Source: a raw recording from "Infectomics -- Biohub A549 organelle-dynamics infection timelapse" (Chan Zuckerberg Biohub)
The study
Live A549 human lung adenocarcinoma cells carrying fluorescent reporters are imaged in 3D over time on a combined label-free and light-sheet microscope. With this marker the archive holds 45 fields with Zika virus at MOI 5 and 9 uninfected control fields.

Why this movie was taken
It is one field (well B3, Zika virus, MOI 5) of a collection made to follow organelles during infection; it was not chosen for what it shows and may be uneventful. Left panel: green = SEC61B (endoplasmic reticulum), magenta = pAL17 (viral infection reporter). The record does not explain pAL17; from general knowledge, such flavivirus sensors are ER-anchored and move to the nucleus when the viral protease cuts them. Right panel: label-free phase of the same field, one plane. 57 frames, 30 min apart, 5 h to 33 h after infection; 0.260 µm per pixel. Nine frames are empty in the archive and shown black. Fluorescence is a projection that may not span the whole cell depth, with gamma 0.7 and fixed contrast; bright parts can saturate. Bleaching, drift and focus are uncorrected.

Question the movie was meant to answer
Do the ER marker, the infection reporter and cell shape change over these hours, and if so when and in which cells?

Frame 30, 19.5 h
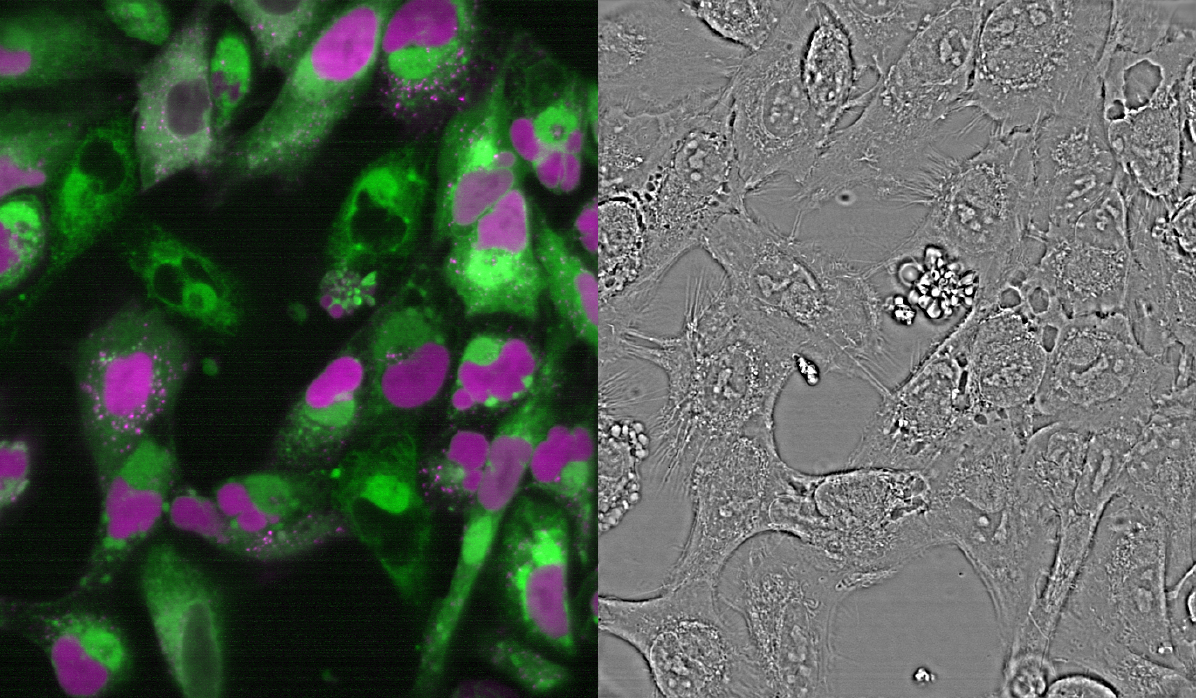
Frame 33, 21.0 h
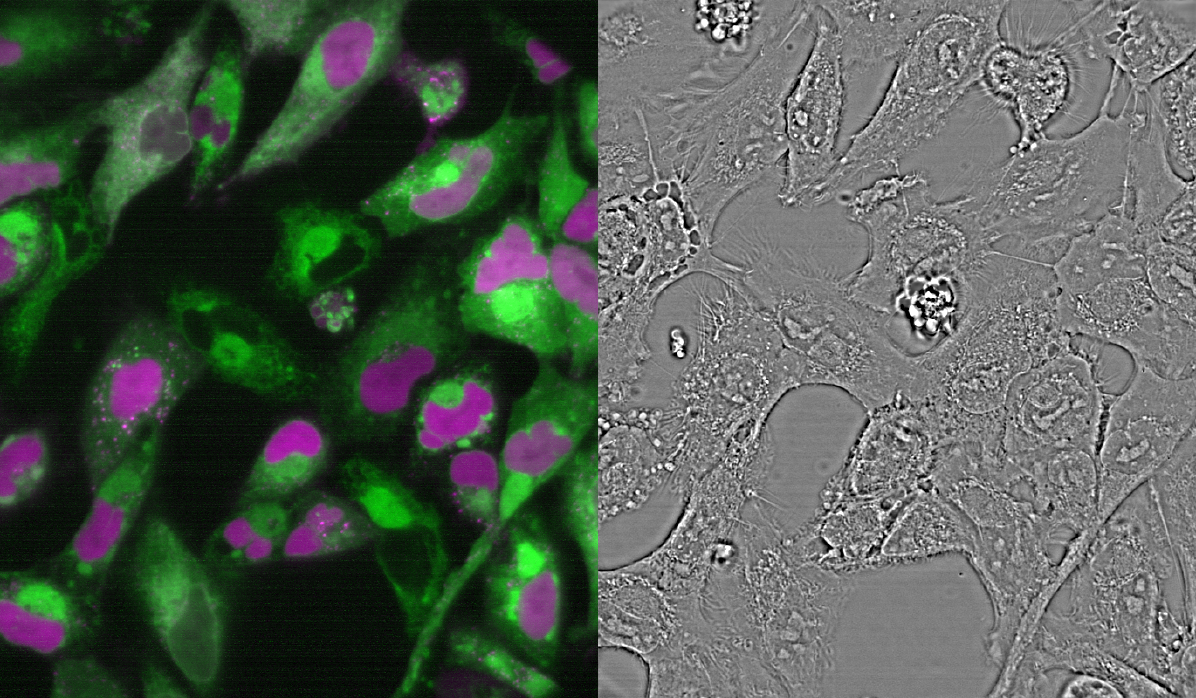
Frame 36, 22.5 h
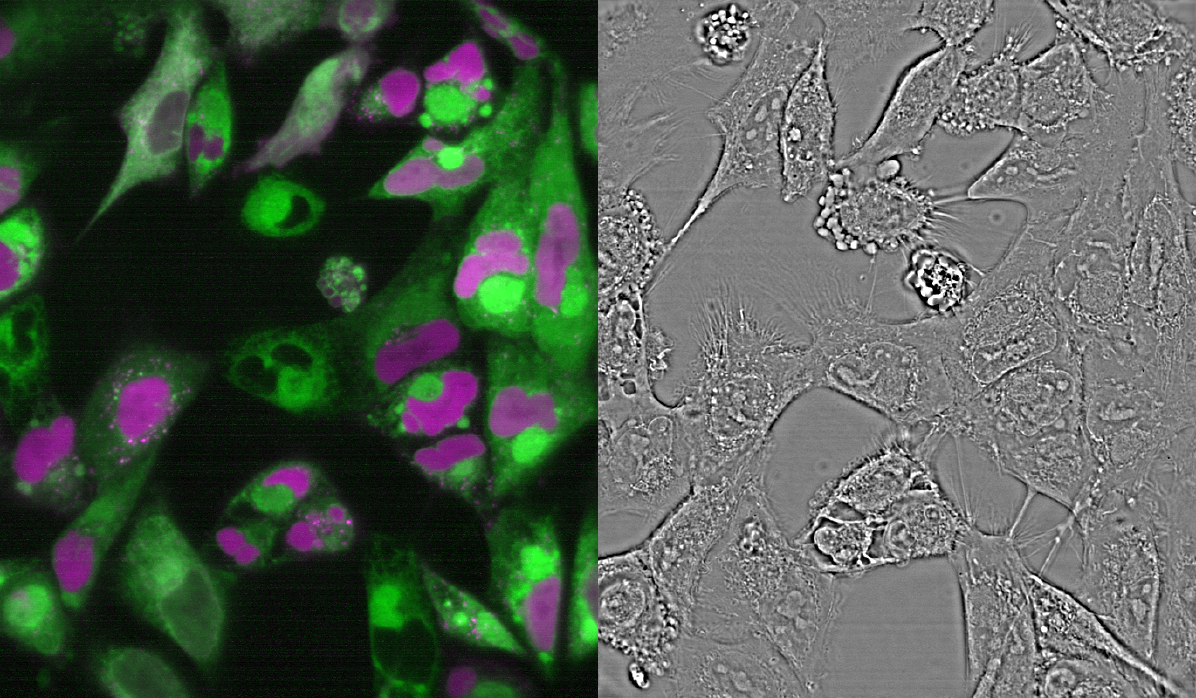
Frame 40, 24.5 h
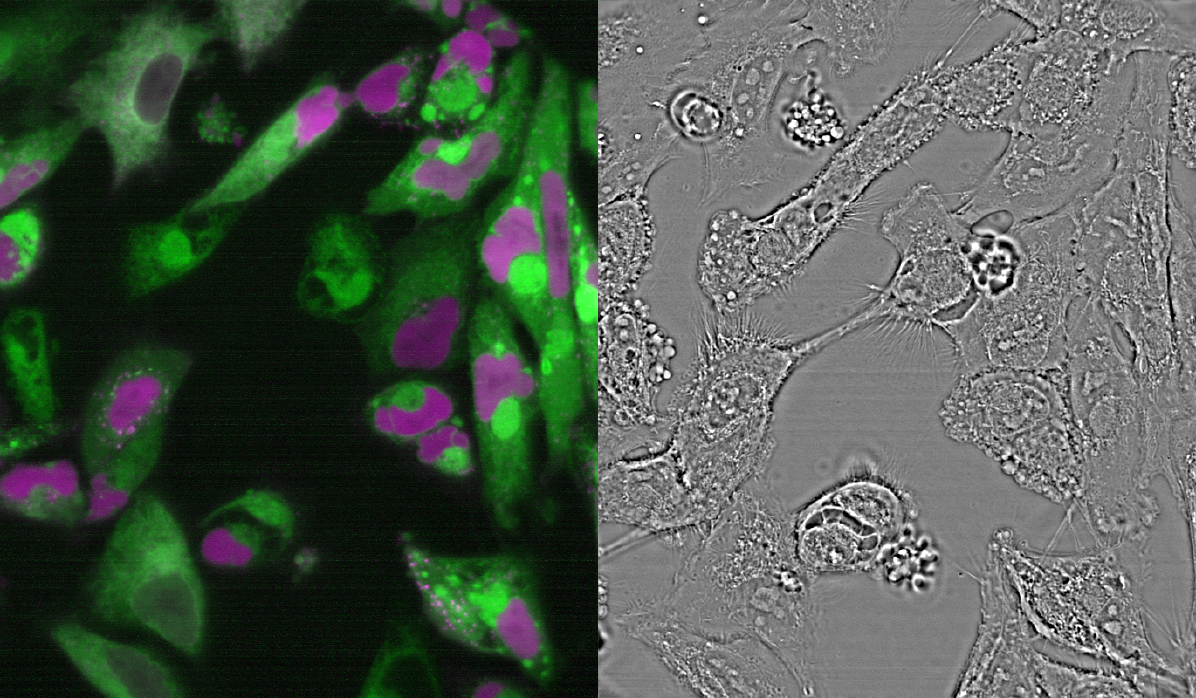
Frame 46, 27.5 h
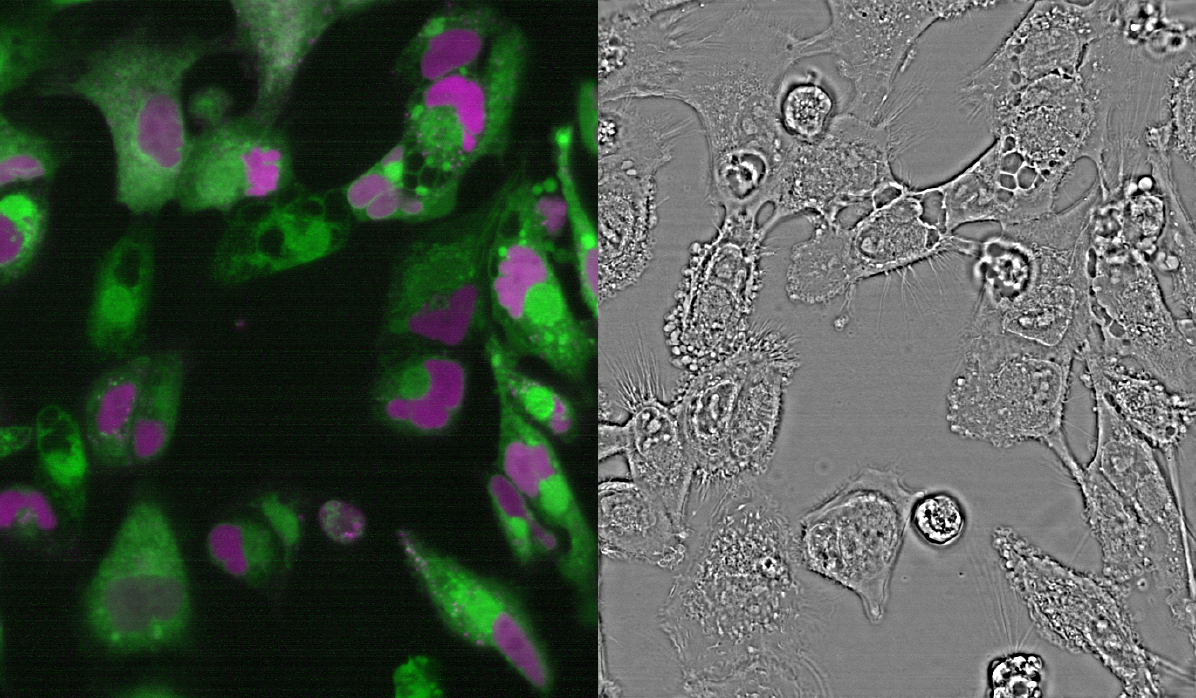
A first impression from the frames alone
A cell keeps a compact ER mass through rounding; one presumed daughter gets most of it and later vacuolates. Seen: pAL17 leaves the nucleus by 20.0 h and the cell rounds by 21.0 h with a dense SEC61B mass still inside. At 21.5 h two cells with diffuse pAL17 occupy its place, and one holds nearly all of the dense SEC61B. That cell fills with SEC61B-bordered vacuoles between 25.5 and 27.5 h, while the ER-poor cell shows none in the sampled frames. Inference: if the compact ER is a Zika replication compartment, it passes through mitosis as one unit and is inherited unequally, giving sisters different viral loads and different cytopathic courses. Tracking is uncertain because a multilobed neighbour with an ER ring lay close by at 20 h.

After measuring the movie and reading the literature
Infected cell divides; one daughter inherits most dense ER
One Zika-infected lung cell divided while keeping a dense clump of endoplasmic reticulum that went mostly to one daughter, but the clump-poor daughter formed vacuoles first, so the clump did not explain the damage.

First, what could not be tested: there is no viral antigen, centrosome or 3D data, so whether the mass is viral and whether viral load is split are unknown. The one testable consequence, different vacuolation, came out against the claim.

The division is real. A Zika-infected cell carries a dense SEC61B mass against its pAL17-filled nucleus. At 20.0 h (frame 31) reporter floods out, as expected at nuclear envelope breakdown, while the mass remains. The cell rounds at 21.0 h and at 21.5 h two cells occupy its place, each refilling a nucleus. The multilobed neighbour is visible separately throughout.

The right daughter has 82-86% of SEC61B at frames 34-37 with 57-65% of area, robust to 5 px changes of outline. The projection matters: the mother's signal fell when it rounded, and once both daughters were flatter the share was 75%, with pAL17 almost as skewed, 69-74%. So inheritance was unequal, but the early figure may be inflated.

Across scored infected divisions, 5 of 8 gave one daughter more than 60%; in one uninfected field 0 of 6 did (51-60%). Of five infected mothers with an off-centre mass, four exceeded 60% (75-86, 77, 72 and 64-67%), but the fifth, in B2, split 54:46. Only the event here exceeded 80%. A B4 cell without a single mass gave 65%. Outlines were unblinded, the grouping was post hoc, control outlines shrunk by 5 px reached 63% in two cases, and wells A3 and A4 gave no scorable division. I therefore claim only that such masses can be inherited unequally.

Phase shows vacuoles first in the ER-poor sister at 25.0 h and at the ER-rich sister's edge from 26.0 h; a neighbour is vacuolated too. The poor sister's vacuoles are obvious in phase but faint in SEC61B. Its nuclear reporter is dimmer and about half in total, compatible with lower load, but the total rose faster (40% v 21%) while its nucleus doubled in area. Neither sister was seen to die.

Inference: the mass is probably a replication compartment, since Zika gathers ER into perinuclear compartments (PMC10754076), though a stress or overexpression aggregate remains possible. One-sided inheritance of a perinuclear inclusion is known for aggresomes (PMC1750924). I found no flavivirus report in my searches of open papers; the record has no paper.

Decisive test: many sister pairs in 3D with a centrosome marker, then dsRNA or NS3 staining.

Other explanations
1. Tracking error (ER-rich cell is the multilobed neighbour): about 3%; it is seen separately at 30 min steps.
2. Projection or focus artefact: as sole cause about 10%; as a contributor likely. Mother signal dropped on rounding, and the share fell from 82-86% to 75% once cells were flatter, but did not vanish.
3. Unequal cell size: explains part. Area share 57-65%; mean SEC61B is still 2.1-4.7 times higher in the rich sister.
4. SEC61B overexpression or stress-related ER aggregate, not viral: 25-30%. None was seen in the 6 control mothers, but only one control field was opened and there is no viral stain.
5. Vacuolation caused by inherited ER: disfavoured by order of onset and by the vacuolated neighbour.
6. Active, centrosome-linked segregation, as for aggresomes, rather than passive position: cannot be separated here.
7. Chance asymmetry of ordinary divisions: not excluded for the 64-77% cases; 6 controls are few.

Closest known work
Nearest opened: PMC1750924 (passages). Polyglutamine aggresomes survive mitosis and are inherited by one daughter, associated with one centrosome. Same: perinuclear mass, one-sided inheritance. Differs: protein aggregate, not ER or virus; there the inheriting daughter often worsens and the other stays normal, unlike here.
PMC10754076 (passages): live imaging of Zika ER clusters merging into perinuclear main replication compartments, cluster division 'rarely recorded'; passages returned concern interphase cells, none describes mitosis or daughters.
PMC9640912 (passages): protease-released NLS reporter plus ER marker in dengue infection; no daughter-cell analysis in the passages returned.
PMC13517270 (searched for mitosis, mitotic, division, daughter, vacuol: no match): Zika NS3 and compartment-like structures.
Abstract openings only: PMC7708840 (dense central ER matrix in Zika) and PMC13337110 (mitotic ER redistribution ensures symmetric inheritance); PMC5180086 (Zika mitotic abnormalities).
Left as new: one-sided inheritance of a compact ER mass in a Zika-infected dividing cell.

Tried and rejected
Neighbour mix-up: rejected by frame-by-frame viewing. Saturation: 0.1% or fewer saturated pixels at frames 34-37. Blank frames: in the main movie frame 9 is the only fully black one, none in the event. Bleaching: field signal falls, so sisters are compared within a frame. Outline choice: 5 px erosion or dilation did not change which divisions exceed 60% except controls at -5 px, where two reached 63%. Different vacuolation: rejected from phase. Not scored: main frames 15-16 (right) and 36-37 (upper left), and crowded control divisions (e.g. frame 46 right). Other control fields not opened; five-movie limit reached.

